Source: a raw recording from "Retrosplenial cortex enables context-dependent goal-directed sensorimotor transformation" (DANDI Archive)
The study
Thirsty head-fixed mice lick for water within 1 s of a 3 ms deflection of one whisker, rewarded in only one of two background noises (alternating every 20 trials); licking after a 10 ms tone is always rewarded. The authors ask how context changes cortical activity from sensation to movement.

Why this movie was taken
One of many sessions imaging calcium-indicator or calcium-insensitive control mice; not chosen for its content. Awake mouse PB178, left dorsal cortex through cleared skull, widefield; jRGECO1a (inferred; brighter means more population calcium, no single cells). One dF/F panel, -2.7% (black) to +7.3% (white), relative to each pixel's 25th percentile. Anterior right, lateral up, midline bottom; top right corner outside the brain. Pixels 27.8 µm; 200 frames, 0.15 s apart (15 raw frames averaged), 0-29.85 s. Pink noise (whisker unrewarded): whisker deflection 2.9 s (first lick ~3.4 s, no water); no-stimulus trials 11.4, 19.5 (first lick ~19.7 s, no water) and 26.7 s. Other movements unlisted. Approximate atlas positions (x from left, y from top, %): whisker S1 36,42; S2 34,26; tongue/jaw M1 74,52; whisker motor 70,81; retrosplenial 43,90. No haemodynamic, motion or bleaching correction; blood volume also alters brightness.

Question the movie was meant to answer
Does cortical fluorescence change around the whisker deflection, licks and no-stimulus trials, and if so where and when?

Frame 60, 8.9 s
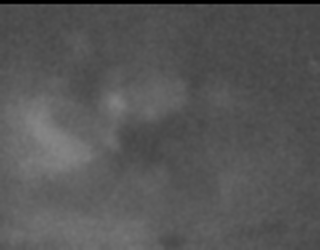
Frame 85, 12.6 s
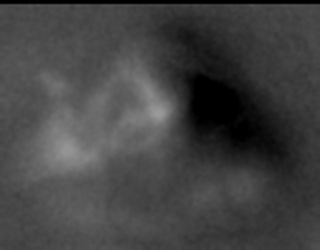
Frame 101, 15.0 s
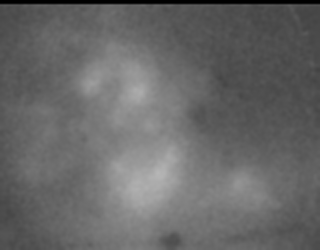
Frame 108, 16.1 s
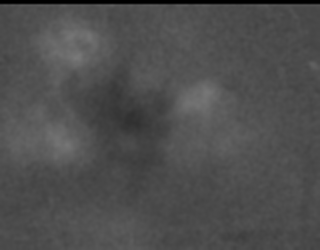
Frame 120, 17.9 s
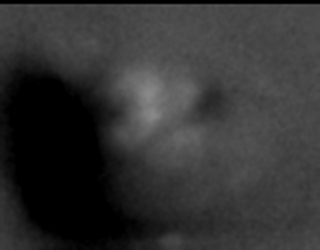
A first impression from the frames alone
Deep, long silence of orofacial cortex with medial frontal patches and face S1 neighbours still active. Seen: an off-scale wedge covers mouth S1 and tongue/jaw M1 at 12.6 s. By 12.8 s its interior partly recovers while a lateral core stays off scale, and a weak shadow is still present at 13.5 s. A bright probable nose S1 focus sits directly at its border, and two medial frontal patches near whisker motor cortex remain raised. Unlike the visual drops it lasts over 1 s and is not repeated at this depth in the movie. Inference: coordinated shutdown of a sensory-motor mouth network after its activity at 12.0 s, possibly as an oral movement was stopped. The slow tail could include blood volume.

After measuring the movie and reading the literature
Mouth cortex briefly dims alone in awake mouse
Once in one 30-second clip of an awake mouse, the brain-surface area that senses and moves the mouth dimmed for about a second and a half while most of the visible brain stayed near normal; dips there are common in other clips, but of 34 counted this was the only one that was both long and confined, and its cause is untested.

Two tests the biological claim needs cannot be run here: there is no jaw or tongue trace, and no haemodynamic correction or electrophysiology. What follows separates what is seen from what is inferred.

Seen: once in this clip, at 12.45 s, a wedge over tongue/jaw sensory cortex, tongue/jaw motor cortex and lateral cortex darkens; at 12.6 s it averages -2.09% (a lower bound, 22% of it clipped), 4.7 robust SD below its median, with the rest of cortex near normal. Parts stay low for 1.65 s. It partly recovers at 12.9 s, dips again at 13.05 s and fades slowly.

How common is it? In five indicator movies I counted 34 dips of this area. Twelve leave the rest of cortex near normal; only this one also lasts a second. The same mouse's long dips are widespread, and PB189's closest matches last one frame. So the region dips repeatedly, but the long, restricted form is 1 of 34.

Parts of the first description fail. The medial frontal patches are above their usual level only in the first frame. The nose focus is real (99th percentile) but turns negative by 13.2 s, and retrosplenial cortex dips at 13.05 s, so confinement is not complete. Posterior drops also last up to 1.2 s.

Could the data handling create it? Clipping flattens the black core and the percentile baseline defines zero, but with a median baseline the event stays (-2.57 against -0.19 elsewhere). Fifteen-frame averaging blurs timing and cannot stretch an event to 11 frames. The 30 s excerpt does limit any claim that it is rare.

Is it neural? The wedge ends inside the brain, whereas 10 of 10 tdTomato dips extend off brain, and the area co-fluctuates at other times. Against this, tdTomato also shows fast falls with a steady corner, and one control clip is thin. I put a calcium fall at about 75%, with blood volume possibly in the tail.

The cause is untested. 'Silence' cannot be claimed from a relative signal. 'Stopped oral movement' has no jaw trace, and the far stronger lick response at 3.4 s has no undershoot. Lick withholding is possible, but onset is 1 s into the trial and other no-lick trials disagree. A local lull fits as well.

The passages of the source paper I read do not describe it. The nearest opened paper, PMC8285666, shows orofacial deactivation after a whisker cue and in correct rejections, with spiking; PMC5444901 covers quiet-wake down states. What remains new is one uncued, long, largely mouth-restricted event.

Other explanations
1. Local down/OFF-like lull (about 40%, within the neural account): for, separate dips in posterior and retrosplenial cortex, and recurring short mouth dips; against, no brain-state measure.
2. Reduced oral drive or lick withholding (about 35%, within the neural account): for, tongue/jaw territory, no-lick trial; against, no jaw trace, late onset, no consistent trial locking.
3. Blood volume as main cause (about 12%; it may well add to the slow tail): for, uncorrected fluorescence, slow recovery, and fast falls also present in tdTomato; against, re-dip within 0.45 s and no vessel pattern of the kind seen in PB176.
4. Stray light, shadow or movement (about 7%): for, the tdTomato mouse shows a dark anterior-lateral shadow, one frame of which correlates 0.50 with the wedge; against, 10 of 10 tdTomato dips run off brain, this one does not.
5. Display and processing (about 6%): clipping flattens the black core, and the percentile baseline sets what counts as negative; using a median baseline leaves the event (-2.57, rest -0.19).

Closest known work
Nearest, PMC8285666 (Esmaeili 2021; opened): same lab; trial-averaged widefield RCaMP deactivation of tongue/jaw S1 and M1, with matching tjM1 spiking, after the whisker cue in delayed-lick hits, and stronger suppression in correct rejections than in misses; tdTomato controls. Same: territory and sign. Different: cue-locked averages at 170-250 ms, versus one 1.65 s event starting 1 s into a no-stimulus trial. Left as new: only the uncued, long, single-event form, n = 1.
PMC5444901 (opened): up/down transitions in quietly awake mice. Same: spontaneous low states. Different: cellular recordings, no mouth-network map.
PMC13313688 (source; opened in passages): orofacial areas are correlated in baseline; no drop described in them.
PMC12632314 (not opened; abstract only): optogenetically induced, not spontaneous, local ON/OFF periods in awake mice.
PMC6859494 (not opened; abstract only): tjM1 activity encodes licking direction.

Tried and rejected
Stray light or shadow: rejected as main cause by the closed-boundary test, which detects it in 10 of 10 tdTomato dips, but it is uninformative in PB185. Movement: fine-texture index at f84-88 does not exceed the movie's 95th percentile, though it reaches it at f87. Raised medial frontal patches: rejected from f85. Uniquely long compared with posterior drops: weakened. Locking to no-lick trials: inconsistent, too few. Post-activity undershoot: not seen after the 3-4 s activation. Speed of fall as proof of calcium: dropped, because tdTomato also falls fast. Template matching: not decisive; PB178's broad drops match weakly (r 0.01-0.48, except 0.78 at f129), a tdTomato frame reaches 0.50. Repetition of the same long wedge elsewhere: not found.

